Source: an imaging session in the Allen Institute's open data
# In superficial motor cortex, some cells follow the tongue and others suppress their neighbours

One neuron in this mouse's motor cortex was put in charge of a water spout. The brighter its calcium signal, the faster the spout approached, and the spout arrived on 96% of trials. Yet the neuron produced large calcium transients several times less often during the task than it did at rest. Many of its neighbours were also comparatively quiet while the spout travelled. They came alive when the mouse licked.

The more revealing part of the session came from driving those neighbours with light, one at a time. The cells that most tightly rose and fell together did not detectably excite each other. About one pair in a hundred showed repeatable suppression, and stimulating one cell pushed down the very neuron that controlled the spout. The circuit appears to be raised together by shared input and locally restrained by inhibition that is strong between only a few partners.

## The circuit and the experiment

Layer 2/3 of motor cortex combines input from sensory cortex, other frontal areas and the thalamus, and passes it to the output neurons below. Its excitatory cells are interwoven with several classes of inhibitory interneuron, which also inhibit each other. In earlier work with this type of task, mice learned within tens of trials to raise the activity of one chosen cell, the conditioned neuron. That cell changed more than most of its neighbours, and its brief bursts drove most of the spout's movement (Daie and colleagues, 2026, bioRxiv preprint).

Here, 80 hand-picked cells were imaged 120 micrometres deep in primary motor cortex, near the top of layer 2/3, in a water-restricted female mouse aged five and a half months. The mouse line pairs the calcium indicator XCaMP-G with the light-gated channel ChRmine. The records do not say which cell class expressed them or how much training the mouse had received.

The session ran through 21 minutes of light stimulation covering 55 of the cells, three minutes of rest, 31 minutes of task, and a repeat of the stimulation. On each trial the conditioned neuron had ten seconds from a cue to move the spout seven millimetres. A lick then released water. The spout withdrew, and the next trial waited until the neuron's signal was low. The gain linking neuron to spout was lowered three times, ending at 42% of its starting value. Licks were registered only when the tongue touched the spout.

Response sizes below are changes in fluorescence as a percentage of each cell's baseline. Shading around curves is the standard error.

## The conditioned neuron succeeded with few large transients

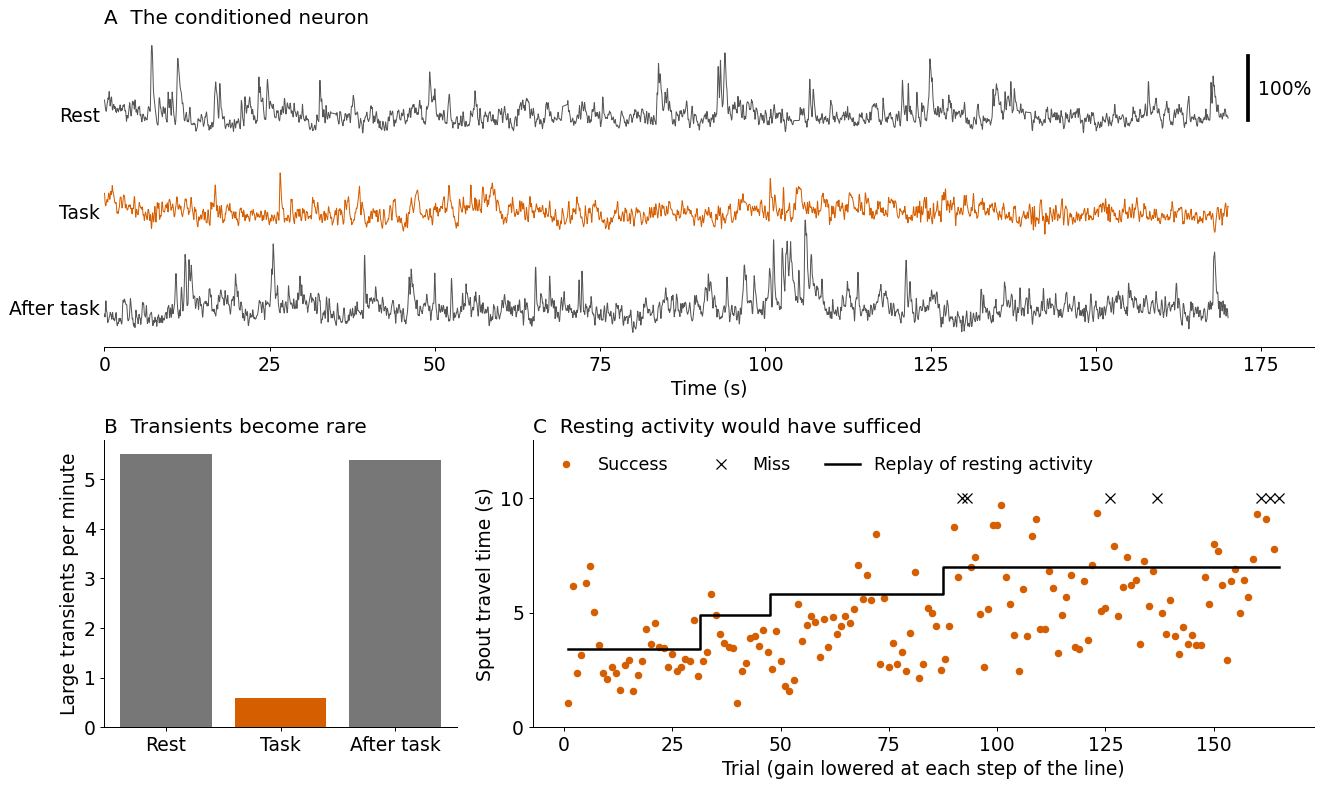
During the short rest, the conditioned neuron produced 5.5 large transients per minute, counting those more than 60% above baseline. These presumably mark bursts of spikes. The rate fell to 0.6 per minute during the task and was back at 5.4 in the stimulation period afterwards. The size of the fall depends on the definition: it was about threefold when smaller transients were included, and twofold to fivefold when they were measured in raw brightness. Other active cells also produced fewer, typically about 70% of their resting rate, but the conditioned neuron had the second steepest fall among 33 such cells.

The spout still arrived on 158 of 165 trials, only eight of which contained a large transient. It could do so because the threshold for movement lay near the middle of the neuron's resting signal. During the task the signal exceeded it 72% of the time, so small fluctuations and measurement noise kept the spout creeping forward. The neuron's resting activity, replayed through the same rule, would have succeeded on up to 86% of trials even at the lowest gain. The mouse achieved 91% there. Real trials were somewhat faster than this replay, but the whole field was about 8% brighter during the task, which more than covers the difference.

Some changes resembled learning. Had the gain stayed fixed, median travel time would have shortened from 2.9 seconds at the start to 1.9 in mid-session, before slipping back. However, the neuron's brightness during trials rose only 4.4% between early and middle trials, while the median cell rose 4.6%. It ranked 41st of 80. Other choices of trials were kinder, but even its best showing, a 10% rise over the first ten trials against 1% for the median cell, placed it only about tenth. It was also more active after reward, when activity earned nothing, than during travel: 10% above baseline against 6%.

This session therefore shows no clear sign of selective learning. A plausible reason is that bursts were hardly needed, so reward gave the circuit little to select. Their temporary loss may reflect a change in arousal or inhibition when the mouse began to work and drink.

## Many cells followed licking

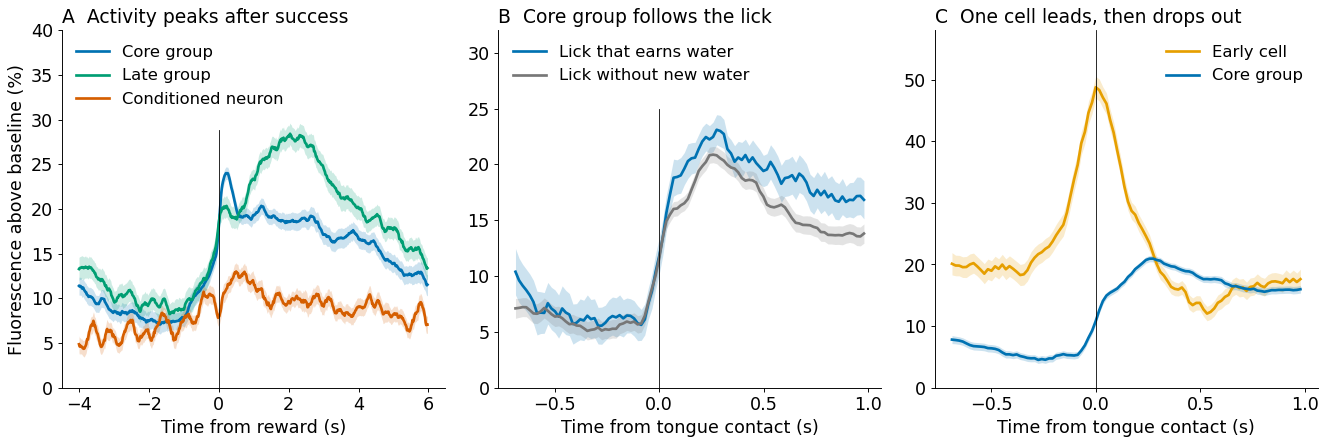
Fifty-two of the 80 cells were more active in the two seconds after reward than in the middle of the spout's travel. The rise exceeded 5% in 32 of them, against about 1% in nearly inactive cells. Only five preferred the travel period. Two sets of strongly correlated cells stood out. A core group of 15 rose by 14% and peaked about 0.2 seconds after reward. A late group of four rose by 15% and peaked two seconds after reward, during drinking.

The core response looks like a reward signal, but water was not needed. After a pause, a lick that released water raised the group by 12.6%, and a lick with no new water raised it by 11.8%. The two kinds of lick recruited nearly the same cells in the same proportions, with a correlation of 0.94. Lick times predicted 28% of the core group's fluctuations in held-out stretches of the session. Cue and reward times predicted 11%, and added almost nothing once licking was known.

The core group began to rise around tongue contact and peaked a quarter of a second later. It probably receives a copy of the movement command, touch feedback from the mouth, or both. Jaw and body movements that accompany licking could contribute too. Brain motion explained only part of the rise after reward, since a typical responsive cell kept 78% of it after allowing for measured motion.

## One cell rose ahead of licking

One cell had a different schedule. It was active while the spout travelled, at 33% above baseline, and fell to 8% during drinking. It was the only cell with a clear increase just after the cue. Before the first lick of a bout it climbed steeply, reaching half its rise about 0.12 seconds ahead of the core group. It peaked at tongue contact and dropped as the core group took over.

Its activity depended on what the tongue had just done. It stood at 13% for licks within a rapid bout, 30% for licks after a pause of half a second to a second, and 56% after pauses longer than four seconds, although about half of that last level was already present during the wait. This early cell thus rises at the change from waiting to licking, but not only then. Some 60% of its large peaks came with no tongue contact within half a second, and may include licks that missed the spout. One guess is that it receives preparatory input and is then inhibited by cells recruited during the movement.

Carry-over between whole trials was modest. Slow trials tended to follow slow trials, with a correlation of 0.32, as expected from the conditioned neuron's slowly wandering level. The core group's response to one reward did not reliably predict its response to the next.

## The same groups existed without the task

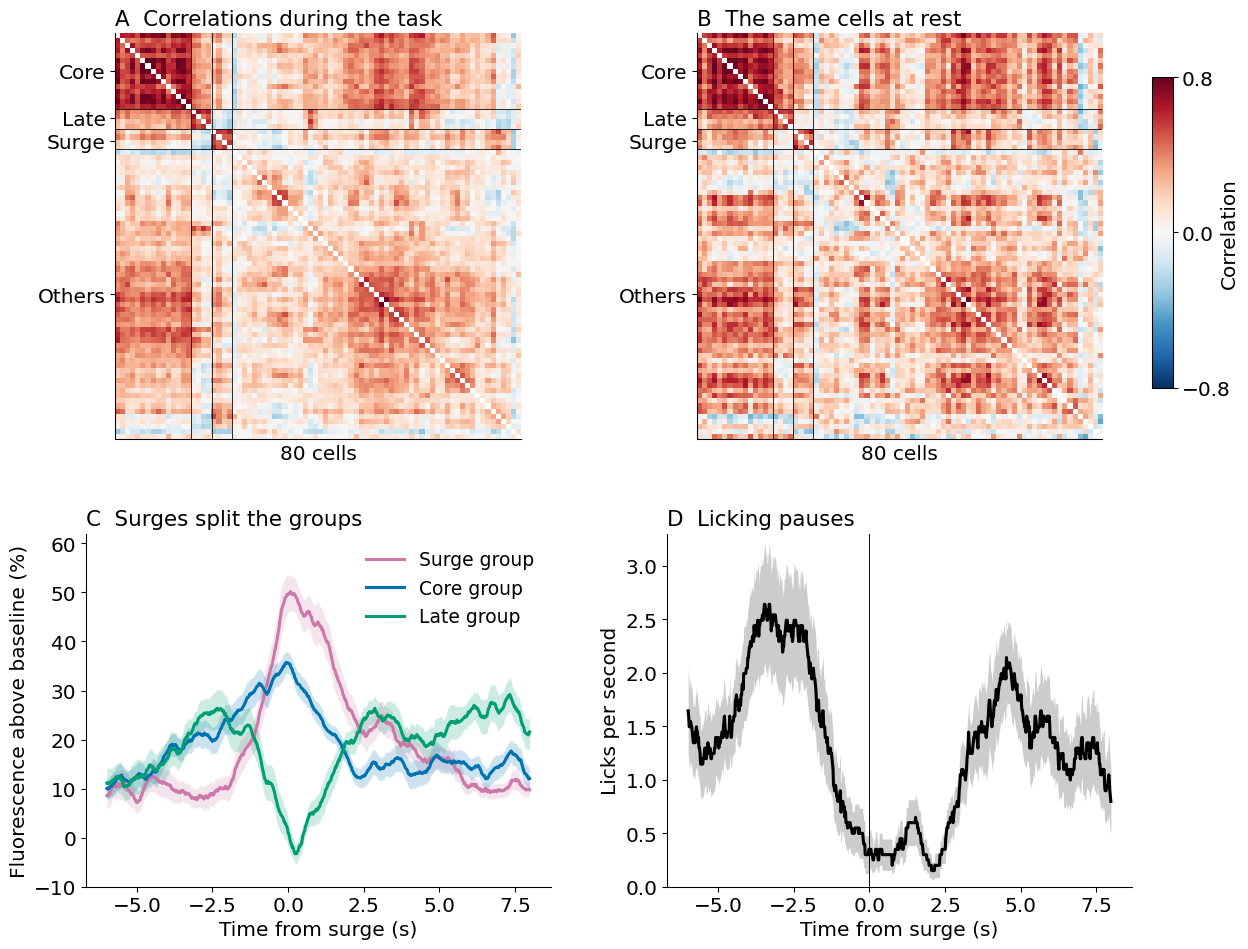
During the task, the median pair of cells had a correlation of 0.18 over half-second intervals. Core cells averaged 0.63 with each other and late cells 0.57. A third set of four, called the surge group here, averaged 0.55 while showing almost no sustained change after reward. Most other cells were more loosely attached or formed small clusters.

These groups were already present at rest, with correlations of 0.63, 0.51 and 0.50. The complete pattern of pairwise correlations matched well between rest and task, at 0.79. Cells that took the largest part in the main resting fluctuation also tended to respond most after reward, with a correlation of 0.56. The task seems mostly to have supplied new timing to existing patterns, which unrecorded movements may also have driven at rest.

Recorded licks did not explain all this coordination. Core cells still correlated at 0.56 after allowing for licks, cues, rewards and brain motion. Background glow from surrounding tissue was also an unlikely explanation: allowing for the signal in seven nearly inactive cells left the correlation at 0.61. The groups probably reflect lasting differences in the input each receives, perhaps because they belong to different cell classes.

## Occasional surges split the groups apart

Twenty-six times during the task, a handful of otherwise quiet cells flared together for about a second, and much of the field joined them. Fifty-four cells rose. The surge group climbed by 38% and stayed high for about 2.5 seconds, and the core group rose by 18%. The late group fell by 14% and the early cell by 24%. Surges often followed a bout of licking, and recorded licks slowed from 2.4 to 0.4 per second. In 17 surges the spout was out of reach, but licking fell almost as steeply in the eight where it stayed within reach throughout.

Surges therefore separate cells that seem alike during drinking. Core cells rose even though licking had nearly stopped, so they cannot simply encode the tongue. Nor did late cells simply fall with licking. They dropped further than at the ordinary end of a bout, and fell in six of the seven surges that had almost no licking before them. Active inhibition is a plausible cause, because some cells that rose in surges suppressed late cells when driven with light.

Similar surges occurred 1.4 to 2.4 times per minute outside the task, against 0.8 within it, and recruited much the same pattern of cells (correlations of 0.82 to 0.87). The late group did not fall on average in those periods. It was about a third brighter in the task than at rest, so it may have had more activity to lose while the mouse worked.

Brain motion increased slightly during surges, and a body movement or a jolt of arousal is the likeliest trigger. Neither was measured directly. A few cells dimmed by about 20% some 1.5 seconds later, several to below their baseline. That delayed dip may be a shadow from dilating blood vessels, which are known to cause substantial and patchy changes in this kind of imaging (Yogesh and colleagues, 2025, eLife).

## Core cells did not recruit each other

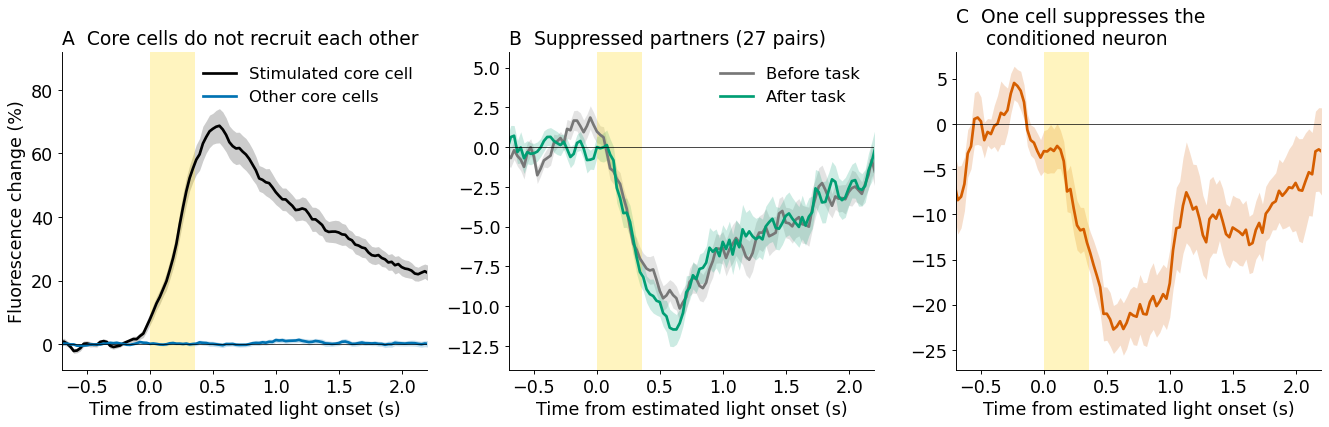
Each stimulation period delivered 1,100 stimuli, about 0.36 seconds long and 1.1 seconds apart. Their times and targets had to be inferred from the responses. Each appeared to be aimed at one cell, though unrecorded neighbours may have been caught too. The same sequence was used twice, so the targets inferred in one period could be checked in the other. Forty-seven of the 55 cells passed that check in both periods, with a median response near 60%.

Ten of these belonged to the core group. Driving one raised its own fluorescence by about 60%, roughly five times its response to a lick. The other core cells changed by −0.3% before the task and +0.1% afterwards, with 95% confidence margins under two percentage points. Their strong correlation is therefore not the result of light leaking between them or of one cell being counted repeatedly. It most probably comes from shared input, although weak connections could matter when many cells fire at once.

The light also exposed differences in the cells themselves. About a second after the peak, core cells retained half their response. Four of the five cells that flared briefly in surges retained only 12 to 22%. Each cell's decay was consistent between periods, with a correlation of 0.80. Differences in calcium buffering or lingering firing could help make some cells' natural signals smooth and others' spiky.

## Single cells suppressed particular partners

Of 2,530 pairings of a stimulated cell with another cell, 27 showed suppression in both periods, or roughly 20 to 40 depending on how the fall is measured. Chance would produce about one, and never produced more than five in 200 shuffles. Twelve cells supplied these effects and 22 received them. The partner's fluorescence fell by about 8% on average, reaching its lowest point roughly 0.6 seconds after the light began. The strongest pairs picked from either period alone were suppressed in the other in all 16 tests, by 5 to 7% on average. Weaker suppression may be widespread, since cells that were never targeted dipped by about 1% after the average stimulus.

The suppressors were not the main followers of the tongue. They lay almost entirely outside the core group and typically changed by less than 1% after reward. Their targets typically rose by about 6% after reward and included both core and late cells. Each link was detected in one direction only.

Eight further pairings, set aside from this count, showed positive responses of 7 to 59%. These probably involved adjacent cells caught by the same light, but without cell positions, electrical coupling or strong excitatory synapses cannot be excluded. Among the rest there was little sign of repeatable excitation.

One cell that suppressed four others also suppressed the conditioned neuron. Stimulating it lowered that neuron's fluorescence by 19%, with a fall on 23 of 24 repeats. This could be measured only after the task. The conditioned neuron evidently had ongoing activity that stimulating a neighbour could reduce. That neighbour was no more active in the task than at rest, however, so it does not explain the missing transients.

Natural correlations gave little hint of these links. Twenty-four of the 27 suppressed pairs were positively correlated during the task, and their median correlation of 0.21 matched the 0.22 of stimulated cells in general. Shared drive apparently outweighs the suppression, so cells can rise together while one holds the other back.

The simplest mechanism is a direct inhibitory synapse. The suppression developed faster than the suspected blood-vessel shadow and affected selected partners, which suggests that the suppressors are interneurons. The core cells may be interneurons too, on the weaker evidence of their continuous, strongly shared activity. In visual cortex, parvalbumin and VIP interneurons are known to follow local network activity closely, while somatostatin cells divide into differently coupled subtypes (Knoblich and colleagues, 2019, Nature Communications). Both identifications remain guesses, and single excitatory cells can also suppress their neighbours indirectly (discussed by Sadeh and Clopath, 2020, PNAS).

## The task left the broad organisation intact

Among the 55 cells recorded in both stimulation periods, the pattern of correlations after the task closely matched the one before it, at 0.90. The repeatable suppressive links averaged 7.8% before and 8.8% after, with no reliable difference. Because those links were chosen for appearing twice, this comparison cannot reveal connections that were gained or lost.

The median direct response to light was also steady, at 57% before and 61% after. Individual cells did change: 12 became more responsive and seven less, some by more than half. These changes bore no relation to the cells' responses after reward, and small shifts in focus or aim could explain them as readily as altered excitability. A cell stimulated again within about 3.5 seconds gave 83% of its usual response, probably because calcium from the previous stimulus was still present. Longer intervals left no deficit.

## What this session can support

These results come from one mouse and from cells chosen by an experimenter, so the fractions do not describe motor cortex as a whole. Much of the field dimmed during the last ten minutes of the task, the median cell to 62% of its starting brightness, and recovered afterwards, probably for optical reasons. The conditioned neuron kept 90% of its brightness, and the population's response pattern after reward was similar early and late.

Within those limits, the session shows a stable set of cell groups engaged by licking and by occasional surges, with sparse suppressive links that their correlations conceal. It also shows that, with a lenient threshold, a neuron can operate a brain-computer interface almost perfectly without any clear sign that the brain has singled it out.

